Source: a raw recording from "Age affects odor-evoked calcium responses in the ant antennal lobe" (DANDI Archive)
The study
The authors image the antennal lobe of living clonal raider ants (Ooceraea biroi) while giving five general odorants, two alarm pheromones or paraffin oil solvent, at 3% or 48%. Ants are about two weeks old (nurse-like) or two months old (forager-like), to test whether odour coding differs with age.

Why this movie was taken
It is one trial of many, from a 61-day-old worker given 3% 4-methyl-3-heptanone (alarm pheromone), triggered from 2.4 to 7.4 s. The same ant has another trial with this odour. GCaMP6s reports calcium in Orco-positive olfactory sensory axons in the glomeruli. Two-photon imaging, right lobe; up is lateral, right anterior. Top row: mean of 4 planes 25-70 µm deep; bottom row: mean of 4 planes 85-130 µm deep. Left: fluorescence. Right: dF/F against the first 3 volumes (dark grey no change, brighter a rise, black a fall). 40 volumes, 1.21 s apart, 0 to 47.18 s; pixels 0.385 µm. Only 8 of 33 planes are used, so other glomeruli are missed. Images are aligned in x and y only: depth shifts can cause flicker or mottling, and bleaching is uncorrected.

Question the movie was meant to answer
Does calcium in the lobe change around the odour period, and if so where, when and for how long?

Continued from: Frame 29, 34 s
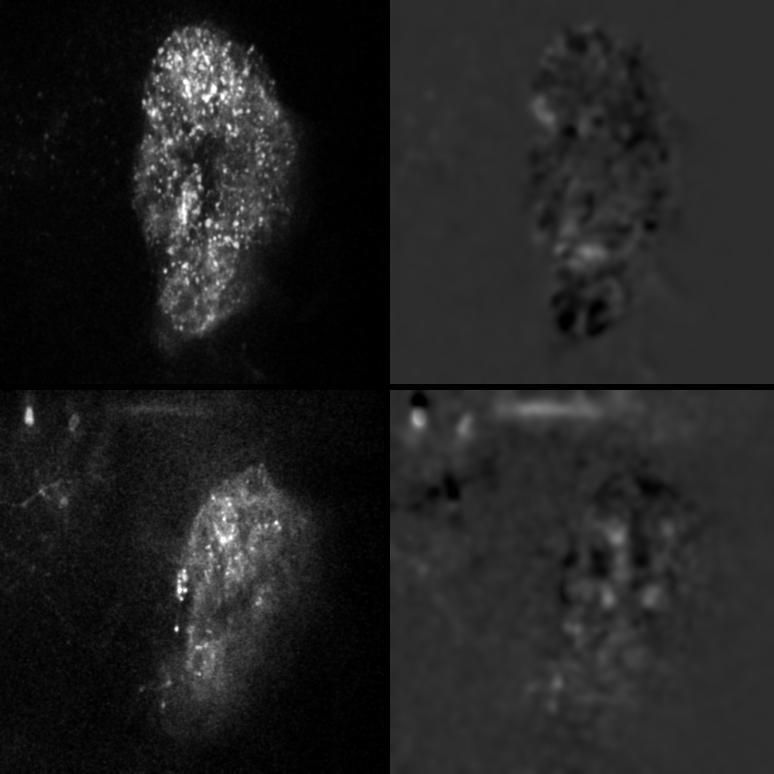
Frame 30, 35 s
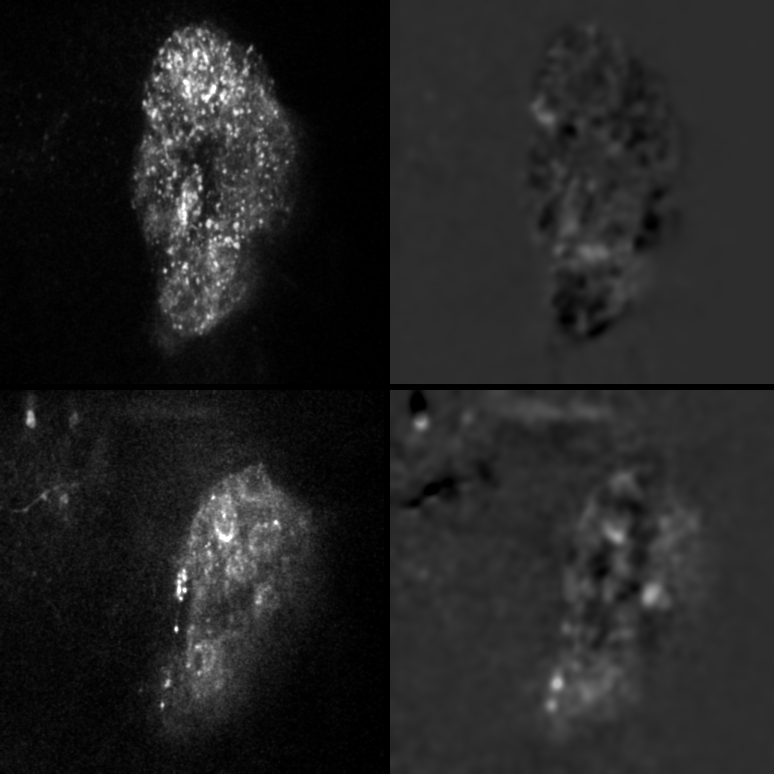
The brain shifts again about 28 s after the odour trigger ended, interrupting its drift back towards the starting depth. Within one volume the deep lobe's lateral tip switches from a fall to a rise, a diffuse rise appears along its anterior edge and medial end, and the posterior-medial marginal puncta brighten. Outside the lobe the band dims and the thin process shows a longer fall. Changes of both signs inside and outside the glomeruli fit displacement, not a delayed odour response.

The anterior deep rise rebrightens as its ring of terminals sharpens, so at least part of its dimming by 34 s was refocusing rather than calcium clearance. The lateral deep patch likewise becomes a crescent matching the bright rim of a terminal ring, while the central patch weakens, as expected if glomeruli are being cut at a different level. In the superficial lobe, the posterior patch persists weakly, with its medial part still raised and its lateral part close to baseline. The medial end stays dark, its cause unresolved.

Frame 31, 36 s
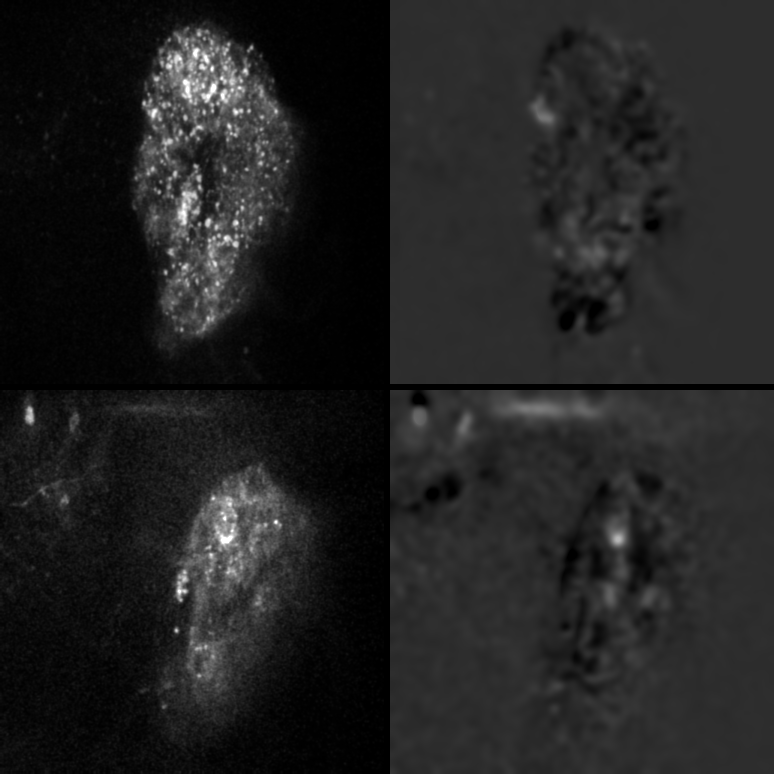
The brain has snapped back from the 35 s shift, which now looks like a brief jolt resembling the one at 29 s: both dimmed the band outside the lobe, brightened the medial puncta and reversed within about one volume. The band and the fine process posterior to the lobe return, while the diffuse rises at the deep lobe's anterior edge and medial end vanish. Such repeated jolts could come from the ant's own muscle contractions, though the frames cannot show this.

The anterior deep rise falls from about 40% to 8% at the same time as the medial puncta and edge rises, so its rebrightening at 35 s was mostly displacement. The central patch partly recovers, so its weakening at 35 s was temporary. The lateral patch contracts to a bright spot on its ring of terminals, as refocusing could cause. The posterior superficial patch recovers slightly, to about 17%, still well below its level before 30 s; a change this small at this stage says little about calcium.

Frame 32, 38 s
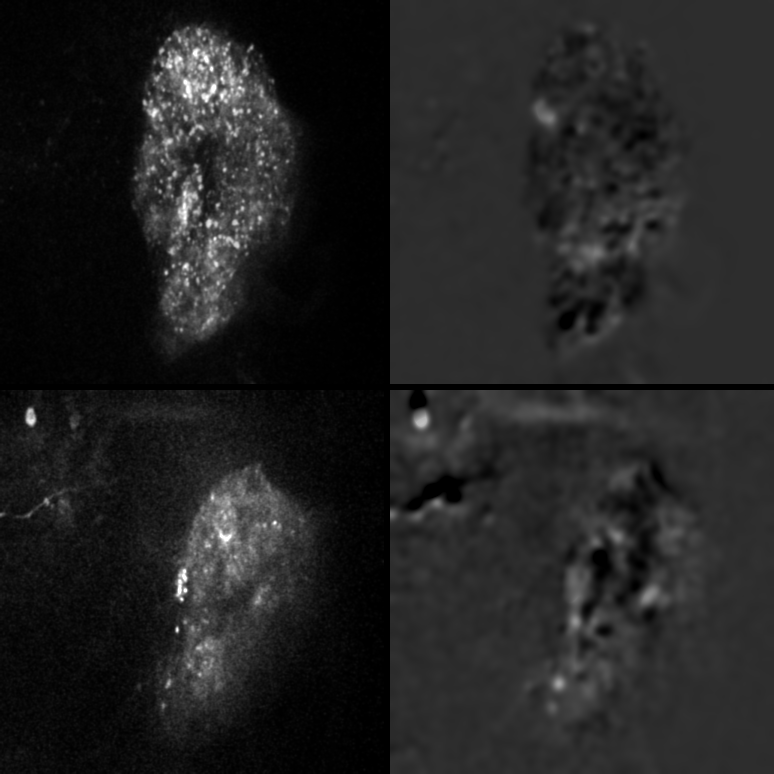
The brain jolts again about 30 s after the odour trigger ended, in much the same way as at 35 s. Within one volume the band outside the lobe dims, the medial marginal puncta brighten, and a diffuse rise returns along the deep lobe's anterior edge. The thin process sharpens while its dF/F shows a long fall flanked by a rise, as expected if it shifted sideways and in depth. The posterior-margin cluster also switches from fall to rise.

The deep lobe's lateral patch collapses as its ring of terminals shrinks to a small cup-shaped remnant, so that rise reflected which section of glomerulus was in view more than presynaptic calcium. The anterior rise sharpens into an oblique streak beside a new fall, so displacement again controls how bright it looks. The superficial posterior patch stays in place with little change, and the medial end remains dark; neither shows a new change that can be tied to the odour.

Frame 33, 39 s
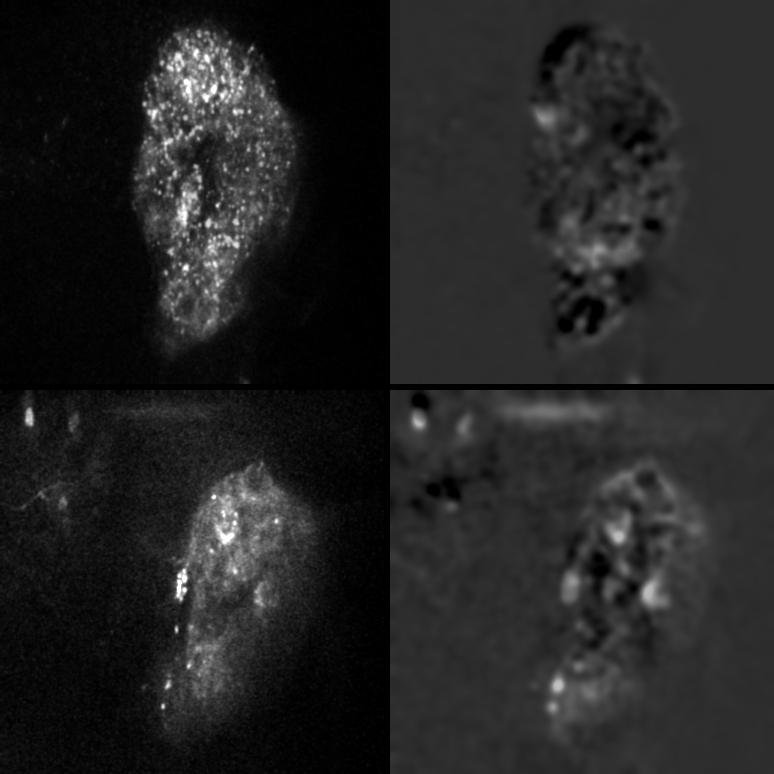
The brain partly rebounds from the 38 s jolt about 32 s after the odour trigger ended, but settles in a different position rather than snapping back as at 36 s. The band outside the lobe returns and the thin process fades, yet the medial marginal puncta stay bright and a second one strengthens. The band and puncta therefore do not always change in opposite directions, so the tissue probably tilts or deforms as well as changing depth.

The deep lobe's lateral ring of terminals reopens from its cup-shaped remnant and the dF/F rise returns in the same U shape, while the anterior streak regains a hook along its own partial ring. Both changes follow which slice of glomerulus is in view, rather than calcium newly entering the terminals. A new fall along the superficial lobe's posterior-lateral edge and a thin bright outline around the deep lateral tip also fit shifted edges. Of the posterior superficial patch, the medial part brightens while the lateral part, beside that new fall, is back near baseline.

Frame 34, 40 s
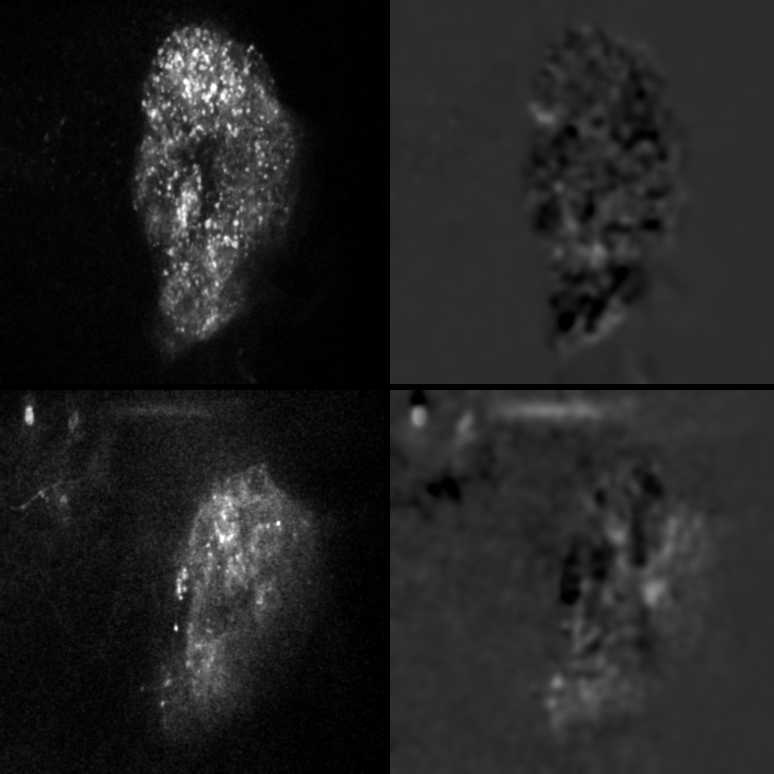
The antennal lobe shifts again about 33 s after the odour trigger ended, this time largely independently of the tissue around it. The band outside the lobe and the paired signal of the compact structure barely change. Within the lobe, however, the deep posterior-margin cluster flips from rise to strong fall, the medial puncta fade, the outline around the deep lateral tip disappears and a diffuse rise appears along the anterior-lateral edge. This supports tilting or deformation of the lobe, rather than a uniform depth change.

The deep anterior and lateral rises both dim as their rings of terminals lose definition, again following which section is in view. The posterior superficial patch shrinks to a thin streak just as the fall along the neighbouring lateral edge vanishes. Their joint loss suggests that displacement now sets much of this patch's brightness, so it can no longer be used to time how calcium clears after the odour. The superficial medial end remains dark, still unexplained.

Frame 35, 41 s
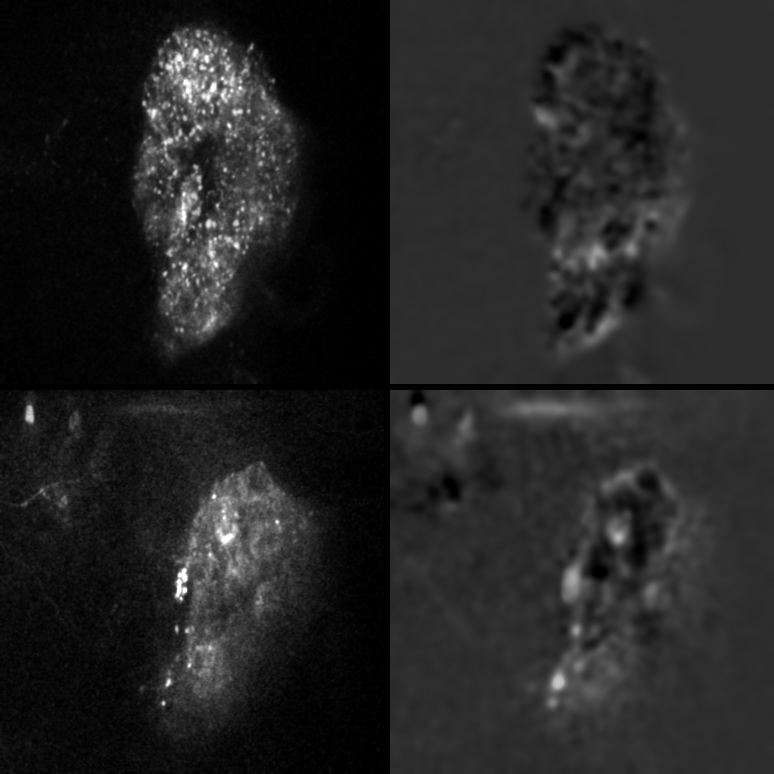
The lobe swings back about 34 s after the odour trigger ended, reversing much of the 40 s deformation while the compact structure and the band outside the lobe again change little. In the deep lobe, the posterior-margin cluster flips from strong fall to rise within one volume, the medial puncta brighten and the outline around the darkened lateral tip returns, as the anterior-lateral haze fades. The lateral ring of terminals sharpens into a cup with a matching dF/F rise, while the anterior rise dims further. Such opposite changes in neighbouring glomeruli fit tilting better than a late calcium response.

In the superficial lobe, the medial part of the posterior patch strengthens slightly just as the fall along the posterior-lateral edge returns beside it, so a displaced margin probably contributes to the patch at this stage. A new mottled rise spans the narrowing toward the medial end, with a faint anterior edge, probably from the same shift. The dark medial end is now bordered by a brighter anterior-medial streak, so displacement probably explains part of its fall, though bleaching remains possible.

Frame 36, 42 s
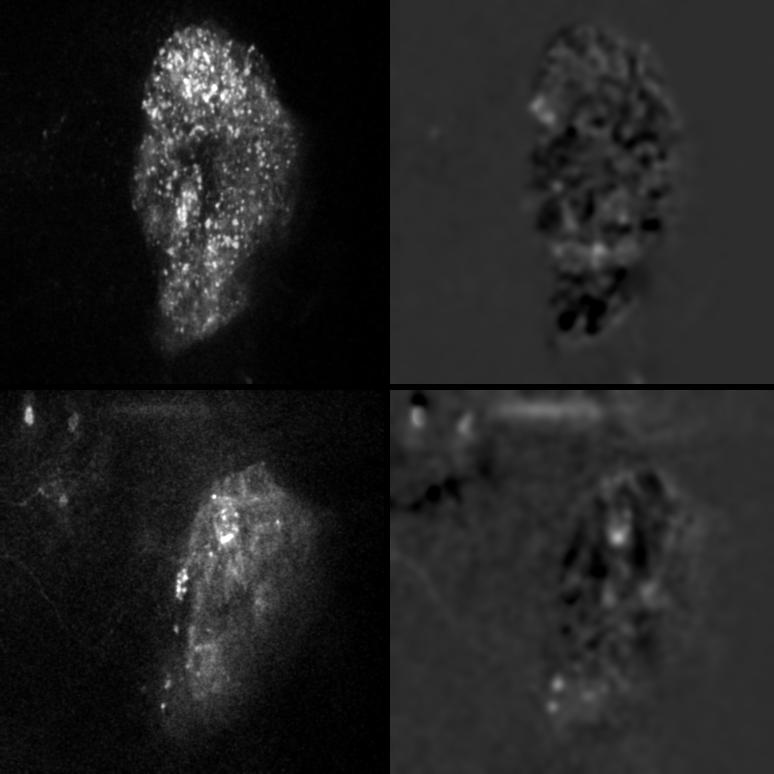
The lobe tilts or deforms again about 35 s after the odour trigger ended, without simply repeating the 40 s position. The deep posterior-margin cluster loses its rise and partly becomes a fall, the medial puncta dim and the diffuse medial rise thins, as at 40 s. This time, however, the lateral ring of terminals stays sharp and keeps its rise, while the anterior rise stays weak at about 20%. The compact structure outside the lobe barely changes while the nearby thin process shows a longer fall, so the surrounding tissue is also shifting unevenly. None of this suggests a late odour response.

In the superficial lobe, the lateral and posterior-lateral falls flatten within one volume, too abruptly for bleaching. The lateral part of the posterior patch returns from below baseline to nearly 30% as they do, so the shift had been hiding it; its medial part is unchanged. The anterior-medial streak fades, but the medial end stays dark.

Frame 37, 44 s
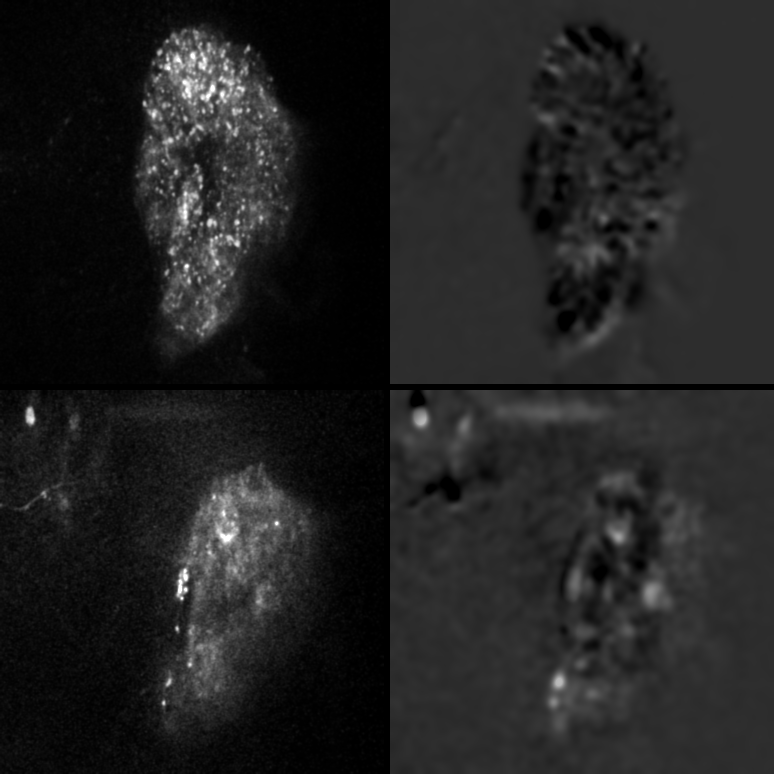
The lobe shifts again about 36 s after the odour trigger ended, and the superficial posterior patch nearly collapses within one volume. Falls appear at the same time along the posterior margin and across the lateral cap, so moving tissue is a better explanation than calcium clearing abruptly after half a minute. The lateral part of the patch drops below baseline while the medial part stays raised, much as at 15 s. Unlike at 40 s, the patch shrinks as nearby falls strengthen, so it is not simply one side of a fixed edge pair. A brighter crescent beside the dark medial end also looks like a shifted lobe margin.

In the deep lobe, the posterior-margin cluster flips back to a rise, the medial puncta brighten and the lateral ring of terminals opens into a cup. The anterior rise strengthens into a compact patch as haze appears beside it. The thin process outside the lobe sharpens too, so refocusing is likelier than renewed sensory firing.

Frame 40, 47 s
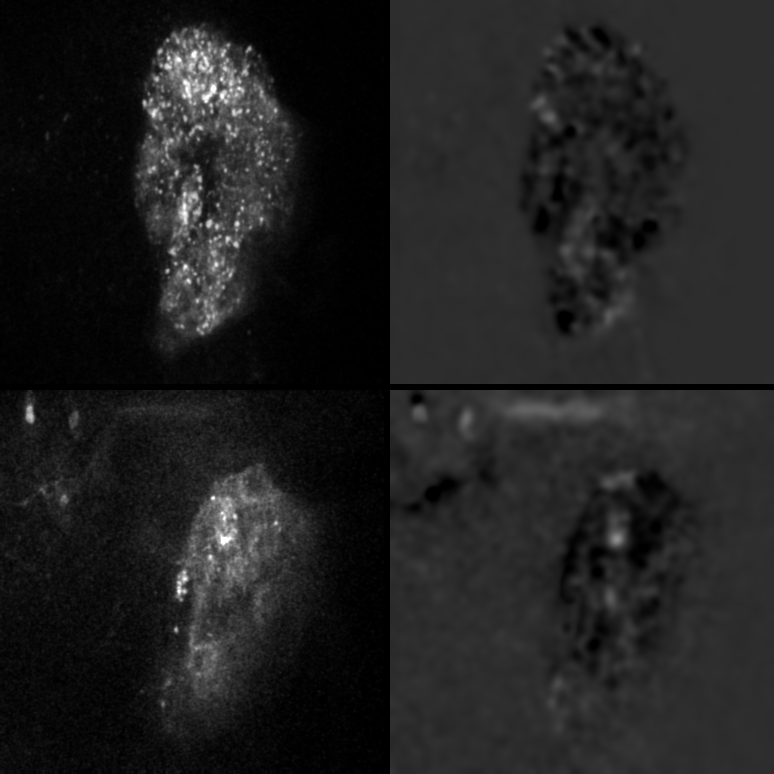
The lobe shifts once more as the trial ends, about 40 s after the odour trigger stopped, and the anterior deep rise disappears. It holds through 45 s, becomes diffuse at 46 s and is gone at 47 s, while the posterior-margin cluster's rise and the medial puncta fade over the same volumes. Calcium clearance alone would not explain this shared loss so late. A ring of terminals meanwhile becomes visible medially with little dF/F rise, and the lateral ring gains bright puncta while its rise narrows, as expected if glomeruli are cut at a new level. In the superficial lobe, the lateral falls weaken and the posterior patch partly returns to about 10%, so its 44 s collapse was temporary; the medial end stays dark, perhaps from displacement or bleaching.

Overall, sensory terminals in two confined regions, one anterior and deep, one posterior and superficial, probably responded to the odour. Both rose during the pulse and outlasted it, both brighten in this ant's other trial with the odour, and neither shows a sustained rise with ethylpyrazine. Movement began near odour onset and rescaled both signals throughout, so their size and duration here are uncertain, and weaker responses elsewhere could be hidden.

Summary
In the ant's antennal lobe, Orco-positive sensory axons end in glomeruli, where spikes let calcium into terminals and drive transmitter release onto projection neurons and local interneurons. GCaMP6s reports that presynaptic calcium. At 0 s the terminals rested near baseline, with small local deviations. By 4 s, soon after odour onset, the brain had shifted, and rises and falls appeared both within and outside the glomeruli. Through this movement two confined regions brightened during the pulse: an anterior deep one from 4 s and a posterior superficial one from 5 s. The deep region dipped as the lobe partly settled at 8 s and recovered by 12 s; the superficial one stayed raised. Another large shift came at 15-18 s, and by 22 s the tissue was settling at a new depth. Both regions faded between 29 and 34 s as the lobe drifted partly back. Brief jolts at 29, 35 and 38 s, then tilting or deformation from 39 to 44 s, repeatedly changed which glomerular sections were sampled. By 47 s the anterior deep rise had gone and the posterior superficial patch was weak, but a lateral deep rise and scattered falls remained.

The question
Yes, probably, in two places. Terminals on the anterior side of the deep lobe rose to about 26-28% above baseline at 5-7 s and about 35% at 12 s. A posterior superficial patch rose from 5 s to about 43% at 7 s, stayed near 30% until about 30 s, and then halved. The same ant's other trial with this odour shows rises at the same two places from about 5 s, in stiller tissue, and its ethylpyrazine trial shows no sustained rise at either. Timing, place and odour therefore agree, although two trials in one ant, without a solvent trial, are limited evidence. Duration is less certain. In the other trial both rises stay high until about 11 s and then weaken irregularly, so a response outlasting the odour by several seconds is supported. The later course here follows refocusing: the deep region rises and falls with puncta on the lobe margin, and part of the superficial patch disappears with shifts at 15 and 44 s. Most other rises and falls, including those outside the lobe, are displacement. Weak or unsampled responses remain possible.

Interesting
1. Brain movement begins within about a second of the odour trigger and recurs long afterwards. The ant may be making a motor response, since 4-methyl-3-heptanone is immediately repulsive to freely moving clonal raider ants (PMC9941220). Confidence is low: this ant's other trial with the odour starts with a smaller shift, and another ant shifts at the onset of 48% ethylpyrazine, so airflow or any odour could also cause it. Filming the body during imaging and comparing solvent trials would test it.

2. Several deep glomeruli show GCaMP6s-filled terminals as rings around dimmer centres (anterior and medial at 28 s, lateral at 39 s), and the anterior rise at 18 s takes the hook shape of its ring. Sensory axons may end mainly in the glomerular rim, leaving the core to other neurites, as reported for honeybee receptor axons (PMC4148592). That interpretation is only moderately secure, since optical sectioning could contribute. Co-labelling sensory axons, projection neurons and synapses in fixed lobes would test it.

3. Both responses outlast the pulse. In projection neurons of another ant, odour responses can return slowly over several seconds or peak after the odour ends (PMC2841603); here prolonged receptor firing, odour lingering at the antenna or slow calcium clearance could do the same at the sensory terminals. Confidence is moderate for several seconds and low beyond about 12 s, because tissue was moving. The full 33-plane stack, three-dimensional registration with a calcium-independent marker and varied pulse lengths could separate these explanations.

